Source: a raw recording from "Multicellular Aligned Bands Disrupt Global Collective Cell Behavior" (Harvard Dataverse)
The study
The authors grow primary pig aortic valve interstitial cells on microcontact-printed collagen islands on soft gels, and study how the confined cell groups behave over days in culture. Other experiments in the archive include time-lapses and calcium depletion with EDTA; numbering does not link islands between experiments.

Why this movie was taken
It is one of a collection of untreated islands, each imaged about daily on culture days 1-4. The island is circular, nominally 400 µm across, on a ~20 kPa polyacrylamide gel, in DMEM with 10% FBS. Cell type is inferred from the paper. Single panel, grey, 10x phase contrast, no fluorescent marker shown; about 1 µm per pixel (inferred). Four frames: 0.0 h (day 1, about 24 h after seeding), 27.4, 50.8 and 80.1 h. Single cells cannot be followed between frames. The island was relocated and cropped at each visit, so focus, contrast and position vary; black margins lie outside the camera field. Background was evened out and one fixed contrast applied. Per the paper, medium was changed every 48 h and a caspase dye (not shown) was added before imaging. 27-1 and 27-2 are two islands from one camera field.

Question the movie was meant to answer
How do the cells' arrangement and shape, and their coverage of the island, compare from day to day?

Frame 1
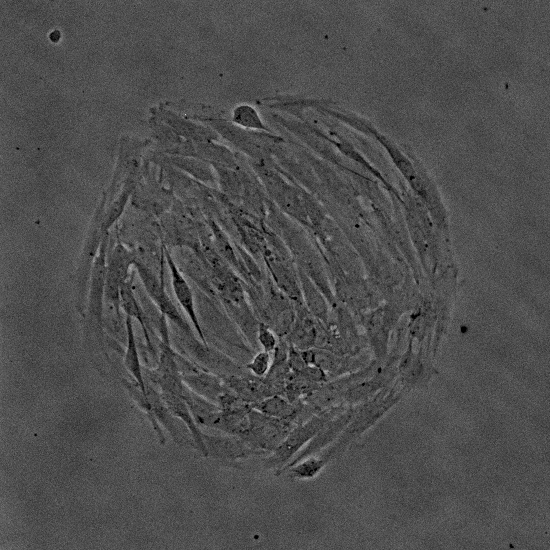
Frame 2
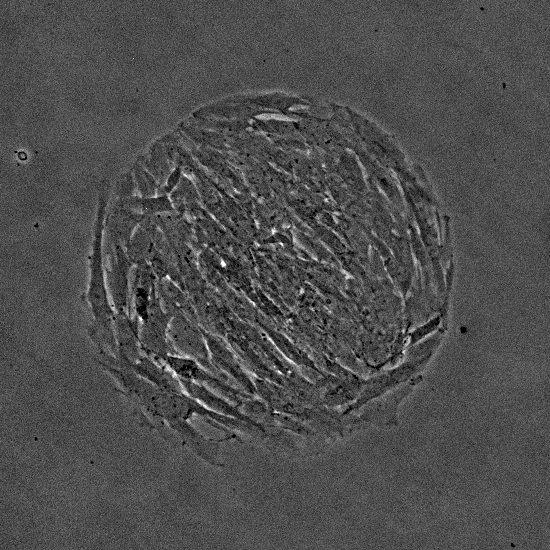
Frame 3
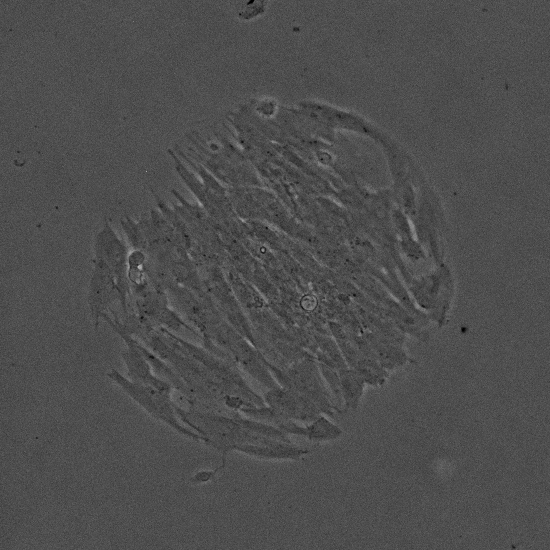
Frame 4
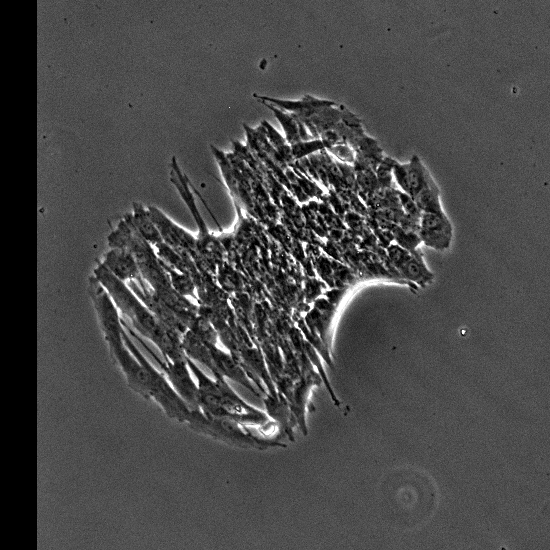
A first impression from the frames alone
The sheet fails where the interior alignment meets the circular rim, near the expected sites of two +1/2 orientation defects. Frames: by 27 h the interior spindles share one diagonal while the flank cells follow the rim, so the two orientations clash at the poles. Coverage is lost at both poles by frame 3, and both are deep bays at 80 h. Established: aligned spindle cells confined in discs commonly settle into a bipolar pattern with two +1/2 defects facing each other across the disc, and defects concentrate stress in some cell layers. Inference: failure may follow the defects rather than simply the ends of long contractile cells. The notes considered axial contraction but not this topology. The two ideas overlap here because both point to the poles.

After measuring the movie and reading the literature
Aligned cell sheet retreats at both ends
In this round patch of heart-valve cells most cells line up along one diagonal by the second day, and by the fourth day the sheet has pulled back from the edge at both ends of that diagonal, but three patches are too few to tell whether the cell alignment or defects in the cell pattern decide where it fails.

The tests that would decide the cause, traction and many islands with off-axis defects, could not be run. A small test on three islands does not separate alignment from defects.

The event itself is real. On day 1 the island is covered by spindle cells. By day 2 the interior shares a diagonal at 133/313 degrees (S=0.96). By day 3 the edge has retreated at both ends, leaving tapering cells that point outward; by day 4 two bays of bare gel flank a dense waist. Both bays, 2 of 2, are centred within 4 degrees of the day-2 axis, and an automatic edge profile finds both. Frames are a day apart and cropped at each visit, so detachment cannot be told from inward movement. Background correction and contrast could not make the bays, whose edges are haloed cell margins.

The two-defect picture holds at 1 of 2 poles. Day 2 has one reproducible +1/2 defect, in the future lower-right bay. The upper-left partner is not robust; there, cells already met the rim end-on. At the lower right a tangential rim band lay outside the defect. Both poles failed, which argues for what they share, the band axis.

Other islands weaken that argument. Of 7 gaps in three islands, 3 lie within 15 degrees of a day-2 axis end (p=0.12) and 4 of a day-3 end (p=0.025); near-rim +1/2 defects match 2 (p=0.086) and 3 (p=0.019); end-on peaks match 3 on day 2 (p=0.027) and 3 on day 3 (p=0.13). In 9-2, the gap at 284 degrees is 66 degrees from the axis but 10 from a defect, and one axis end keeps its cells. In 8-2, two of three gaps miss the axis by 24 and 70 degrees, and one was thin or bare from day 2. An interior +1/2 in 9-2 leaves no hole. Gaps were hand-read and values are uncorrected. Island 2-1 could not be scored.

I still favour aligned contractile cells pulling back at the ends of their band, at about even odds. Contraction is inferred. Defects near poles follow geometrically from one axis inside a tangential rim, so coincidence does not show cause.

The source paper's title names multicellular aligned bands and its archive includes traction with banding; its text could not be opened. From memory, unchecked, it reports detachment at band ends. Of papers opened, the nearest describes two +1/2 defects in discs of spindle cells; another links defects to epithelial holes. What remains new is a coincidence in a few valve-cell islands.

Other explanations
(1) Near-rim +1/2 defects as cause, about 20%. For: day-3 near-rim defects are within 15 deg of a gap in 3 of 3 cases (9-2 two, 8-2 one), day-2 in 2 of 3, third 16 deg away; 9-2 gap at 284 deg is explained by a defect and not by the axis. Against: the main upper-left bay has no reproducible defect; main day 3 has none; 4-5 of 7 gaps have no defect within 15 deg; 9-2 interior +1/2 near 55 deg, r/R about 0.3, leaves no hole by day 4. A single axis inside a tangential rim itself requires defects near the poles, so the ideas are confounded. 
(2) Uneven printing or adhesion, about 15%: main poles were covered on days 1-2 and bays are opposed on the axis; but the 8-2 gap at 243-267 deg was thin or bare from day 2. 
(3) Medium change, dye addition or handling peeling a weak edge, about 10%: possible trigger, does not choose the site. 
(4) Local cell death, about 5%: dye not shown; not testable here.

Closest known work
Nearest opened: PMC8767198, which summarises that spindle cells in a small disc stably form two +1/2 defects under tangential boundaries; the pattern is the same, sheet loss is not covered. What is left as new is only the coincidence of rim loss with such poles in valve cells. 
PMC13469578 (opened): simulations, and cited MDCK work on polyacrylamide, link hole formation to defects; epithelial, interior holes. 
PMC8478414 (opened): confined fibroblasts turn from circumferential to radial at the rim between 24 and 48 h, needing contractility and cell-cell adhesion; all round the rim, rigid substrates. 
PMC10019763 (opened): stationary +1/2 defects in myoblasts nucleate bilayers, an opposite outcome. 
PMC10334361: source paper, not opened; aligned bands in the same islands. 
Duclos 2017: not opened, known through a check.

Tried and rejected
Texture segmentation spilled past the rim and across bays; rejected. Automatic edge profile found the main bays but missed visible gaps in 9-2 and 8-2, so its negatives do not count. Rim obliquity: day 1 fails everywhere (p=0.13, 0.17, 0.26, 0.45); 8-2 day 2 p=0.12 and day 3 p=0.47; 9-2 p=0.008 (day 2, but values only 0.13 v 0.05) and 0.028 (day 3). Any-radius day-2 defects: 2/7 gaps, p=0.22 (15 deg), 4/7, p=0.033 (25 deg). At 25 deg: axis day 2 4/7 p=0.12, day 3 5/7 p=0.025; near-rim defects 3/7 p=0.033 and 3/7 p=0.052; end-on 3/7 p=0.086 and 4/7 p=0.10. Gap arcs and tolerances were chosen after seeing the images, the main island was picked for its bays, and p values are uncorrected. Day-4 defects in bare gel or halo rejected. 2-1 not scored.

